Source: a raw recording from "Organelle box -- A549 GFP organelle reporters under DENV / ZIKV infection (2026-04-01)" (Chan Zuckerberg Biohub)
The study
Live A549 human lung adenocarcinoma cells, each well carrying one GFP-tagged organelle marker (SEC61B, TOMM20, EEA1 or CLTA), were imaged in 3D every 6 h, uninfected or infected with dengue or Zika virus, two replicate wells each.

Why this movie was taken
It is one of 18 dengue fields with the CLTA marker (wells D3, D4; this one is D4), alongside 17 Zika and 17 uninfected fields; it was not chosen for what it shows. Left: GFP-tagged CLTA, a marker for clathrin-coated vesicles, as a maximum projection that may not span the cells' whole depth (gamma 0.7, fixed contrast; the brightest parts can saturate). Right: label-free phase reconstructed from brightfield, one plane. 0.352 µm per pixel. Four frames, at 0, 6, 12 and 18 h after the first frame. Filming began a few hours after virus was added; exact delay and dose are not given. No channel reports which cells are infected. Cells can move, divide or detach unseen between frames. Bleaching, drift and focus are not corrected. Fields of one well may overlap and are not independent replicates.

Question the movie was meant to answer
In a dengue-infected well, do the CLTA signal, cell shape or cell cover change over 18 h, and if so, how?

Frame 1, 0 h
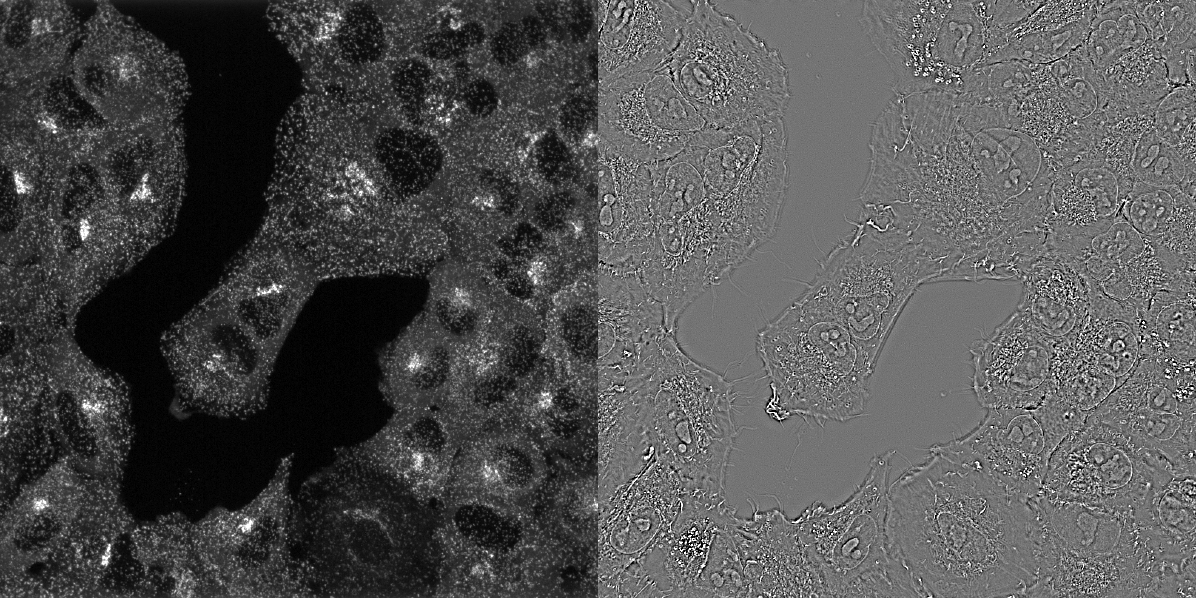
These A549 cells form an epithelial sheet in which clathrin sorts cargo at two main sites. CLTA is a light chain of the clathrin triskelion, which assembles into coats on the plasma membrane, where it drives endocytosis, and on the trans-Golgi network and endosomes. Here CLTA marks both pools: fine puncta scattered to the cell margins, probably mostly coated pits and vesicles, and a bright cluster beside most nuclei, probably trans-Golgi and recycling endosomes. The fainter haze between them fits unassembled triskelia, and nuclei stand out as dark gaps.

Dengue virus is known from other work to enter many cells by clathrin-mediated endocytosis, replicate on ER membranes and leave through the Golgi. The movie therefore asks whether infection later alters clathrin distribution, cell shape or attachment.

A few hours after virus addition, the cells look well spread and attached, with intact nuclei and nucleoli and no widespread rounding. They border a branching cell-free gap, into which two adjoining nucleated cell bodies project; fine fibres and a ruffled tip suggest active or recently retracted edges. Cells already differ: one large cell has a looser juxtanuclear cluster, and another, low in the field, carries little CLTA, perhaps from lower expression. Neither difference identifies infection.

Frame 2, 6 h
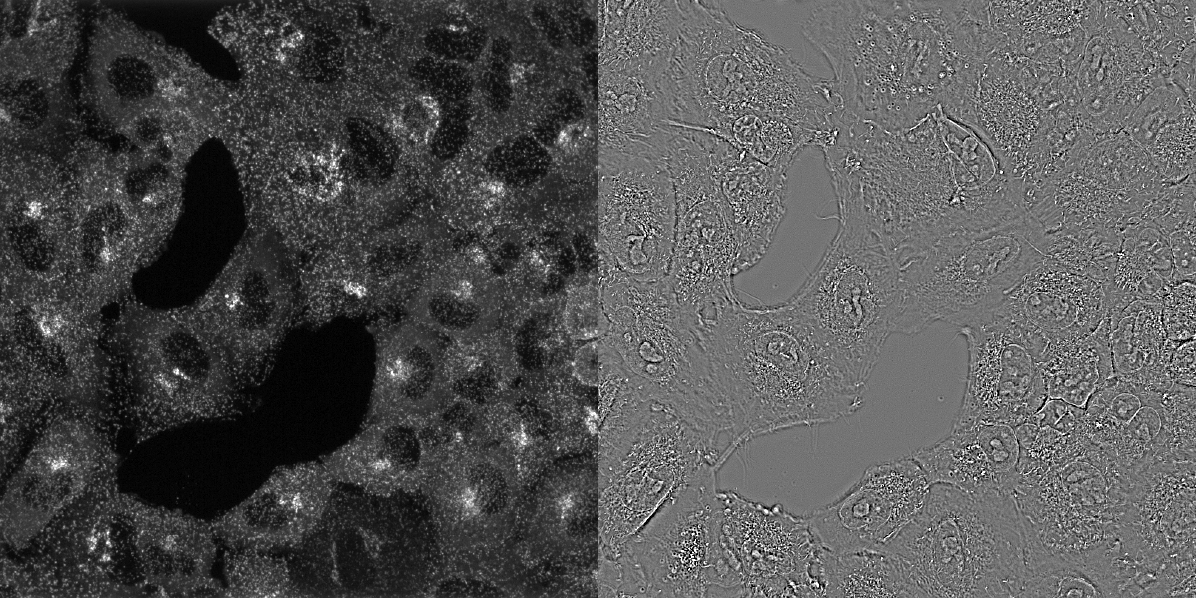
The sheet is closing its gap by spreading and migrating. Cells from both sides have met across the branching space and cut it into separate pockets, and the total open area is much smaller. The two projecting cell bodies, probably the same pair, have moved apart and flattened, and one now meets the opposite bank. This favours the earlier reading of active edges over retraction. Another cell, with a compact CLTA cluster, now occupies the margin beside the large cell. The smooth, concave pocket borders would fit contractile actin under tension, though actin is not labelled.

Clathrin keeps its two-pool layout: puncta still reach the new margins and most nuclei keep a neighbouring cluster. In the large cell the cluster has loosened further into an open ring of puncta, perhaps from Golgi or endosome dispersal during spreading; infection is possible but untested. The low-CLTA cell remains dim. Apart from rounded profiles at the right edge, which could be dividing or dying cells, cover has grown, with no sign of widespread cell damage.

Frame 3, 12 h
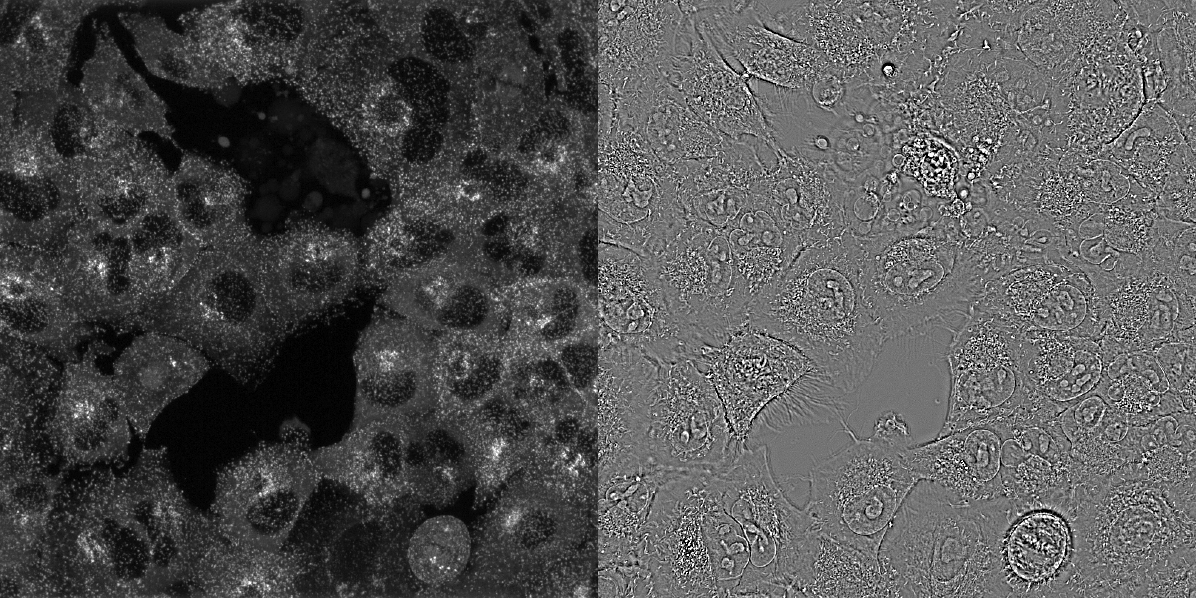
Cell death has interrupted closure of the sheet. Surviving cells have covered the former upper pocket and narrowed the lower one by about a fifth, yet cover stays near 89% because a new space of about 2000 µm² has opened where a cell died. There a shrunken, granular remnant lies among blebs and fragments that carry only faint, diffuse CLTA. This fits apoptosis followed by membrane rupture and loss of tagged clathrin. The dead cell is probably the large loose-cluster cell: the remnant lies where its cluster was, and the neighbour with a similar ring of puncta beside a bent nucleus still borders the space. Infection or ordinary turnover could be the cause.

Two survivors are probably dividing. Beside the lower pocket, an angular cell has drawn in on fine retraction fibres and shows no nuclear gap in CLTA, which suggests early mitotic rounding. Next to the low-CLTA cell, a rounded cell has fringing fibres, a central band like a metaphase plate and diffuse CLTA without a nuclear gap, as expected once the envelope breaks down.

Many juxtanuclear clusters have loosened: areas brighter than three times the median cell level have fallen from 1.7% to 1.0% of cell area since 6 h. Median CLTA is unchanged and puncta away from the clusters remain nearly as dense, so bleaching or defocus alone is unlikely; clathrin has probably spread from trans-Golgi or endosomal membranes. The low-CLTA cell stays dim and attached.

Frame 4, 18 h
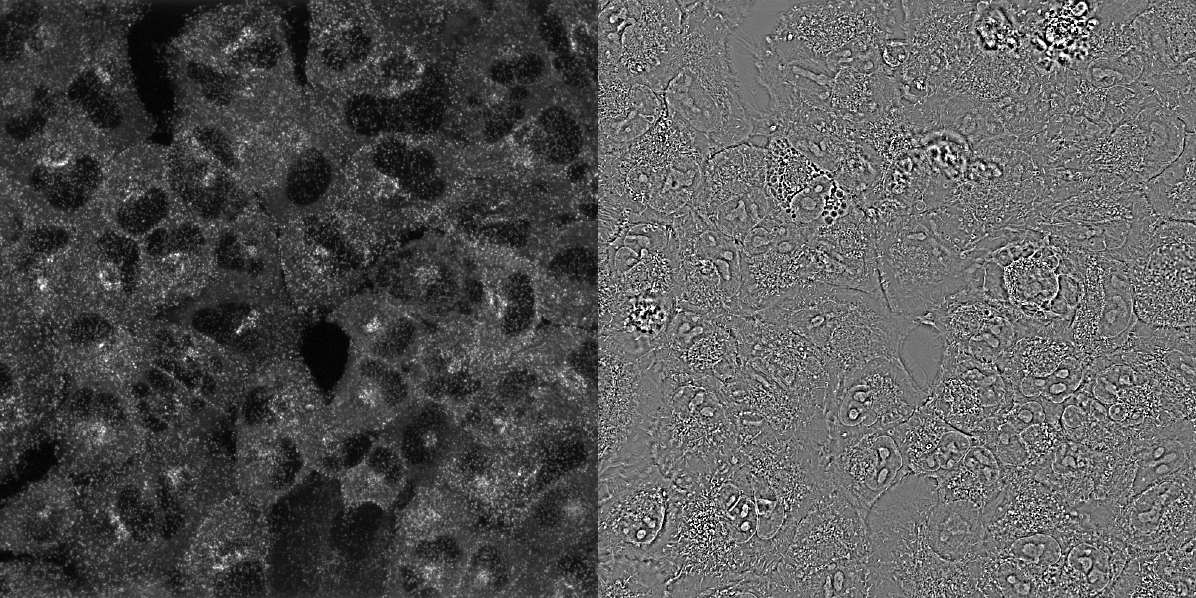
The surviving cells have closed most of both openings, raising cover to about 98%, so the death seen at 12 h did not stop the sheet from spreading. Nucleated, CLTA-positive cells now occupy the space around the remains, and the lower pocket has shrunk to a teardrop of about 280 µm². A larger opening, about 17 µm wide, persists near the top beside a thin slit, with another small gap at the left edge. Granular debris still lies over the newly covered area, and further clumps near the top edge suggest more death or displaced remains. Several cells, one close to the remains, are packed with phase-dense granules or vacuoles, possibly engulfed debris, lipid or stress.

The rounded cell beside the low-CLTA cell is gone and flat cells occupy its place, consistent with completed mitosis, though its daughters cannot be traced. Where the angular, fibre-fringed cell stood, lobed nuclei now flank a straight border, which favours division there too.

The two clathrin pools have diverged. Peripheral puncta remain nearly as dense, but the bright juxtanuclear clusters have largely dispersed or dimmed: areas above three times the median cell level now cover 0.2% of cell area, against 1.0% at 12 h. Median CLTA has not fallen, so simple bleaching cannot explain this, and defocus would have cost the puncta first. Clathrin has probably left, or spread with, trans-Golgi and endosomal membranes. Infection is a candidate cause, but this field alone cannot assign it.

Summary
Clathrin in these A549 cells occupies two pools: puncta out to the cell margins, probably coated pits and vesicles, and a juxtanuclear cluster, probably trans-Golgi and endosomes. At 0 h the sheet bordered a branching gap. By 6 h cells had spread and met across it, dividing it into pockets, while both pools persisted. By 12 h cells had covered the upper pocket, but a cell beside it, probably the large loose-cluster cell, had died, leaving granular remains with faint, diffuse CLTA in a newly opened space. A rounded and an angular cell, both probably mitotic, were replaced by flat cells at 18 h. Survivors had by then covered most of the open area, leaving a teardrop and some gaps near the edges. Spreading and migration, probably helped by division, thus outpaced local death. Meanwhile most bright juxtanuclear clusters dispersed or dimmed, while peripheral puncta remained. Most cells stayed flat, attached and nucleated.

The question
Yes for change; the cause is only suggested. Cell cover rises from 80% at 0 h to 89% at 6 h, stalls at 89% at 12 h as death offsets spreading, and reaches 98% at 18 h. Cell shape changes locally: edge cells flatten, one cell is reduced to fragments and others round or contract, without widespread rounding. CLTA changes most in its juxtanuclear pool: areas above three times the median cell level shrink from 2.1% of cell area at 0 h to 1.7, 1.0 and 0.2%, while median CLTA holds and puncta thin only slightly. In three uninfected fields of the same archive such areas also shrink, but keep 43 to 67% of their initial share; in this and two other dengue fields they keep 6 to 18%. The two other dengue fields stayed about one-third open, so confluence alone is unlikely to explain the loss. Exposure to dengue is therefore associated with greater cluster loss, but with two wells per condition and infection unmarked in each cell, causation is not shown. Uninfected sheets also close their gaps, so rising cover is not a dengue effect.

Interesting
1. Juxtanuclear clusters disperse by 12 to 18 h, more in the dengue fields than in the uninfected ones. This could reflect trans-Golgi or recycling-endosome dispersal, or loss of coats from intact membranes. In other cell lines, dengue and Zika infection, or dengue NS1 alone, expands and disperses the GM130-marked Golgi [PMC8648732]. Confidence is high for the change, moderate for the link to dengue, low for mechanism. Blinded scoring of 3D stacks from more wells, with TGN46 and dengue NS3 or dsRNA staining, would test it.

2. A broad, flat low-CLTA cell low in the field seems to persist attached throughout, at half the median level or less; a dim cell still lies there at 18 h. Reporter silencing or low expression is likelier than clathrin loss. Confidence is moderate, since six-hour gaps weaken tracking. Staining total clathrin and measuring transferrin uptake would separate these.

3. Granule- or vacuole-packed cells and clumps appear at 18 h, one near the earlier death site. The two other dengue fields also show dense clumps at 18 h, and the three uninfected fields show none as large, which hints at late stress or death in dengue wells. But a cell at the upper gap margin already had dense granules at 0 h, so lipid droplets are also plausible. Confidence in identity is low. Lipid and lysosome dyes, a caspase reporter and faster imaging would help.

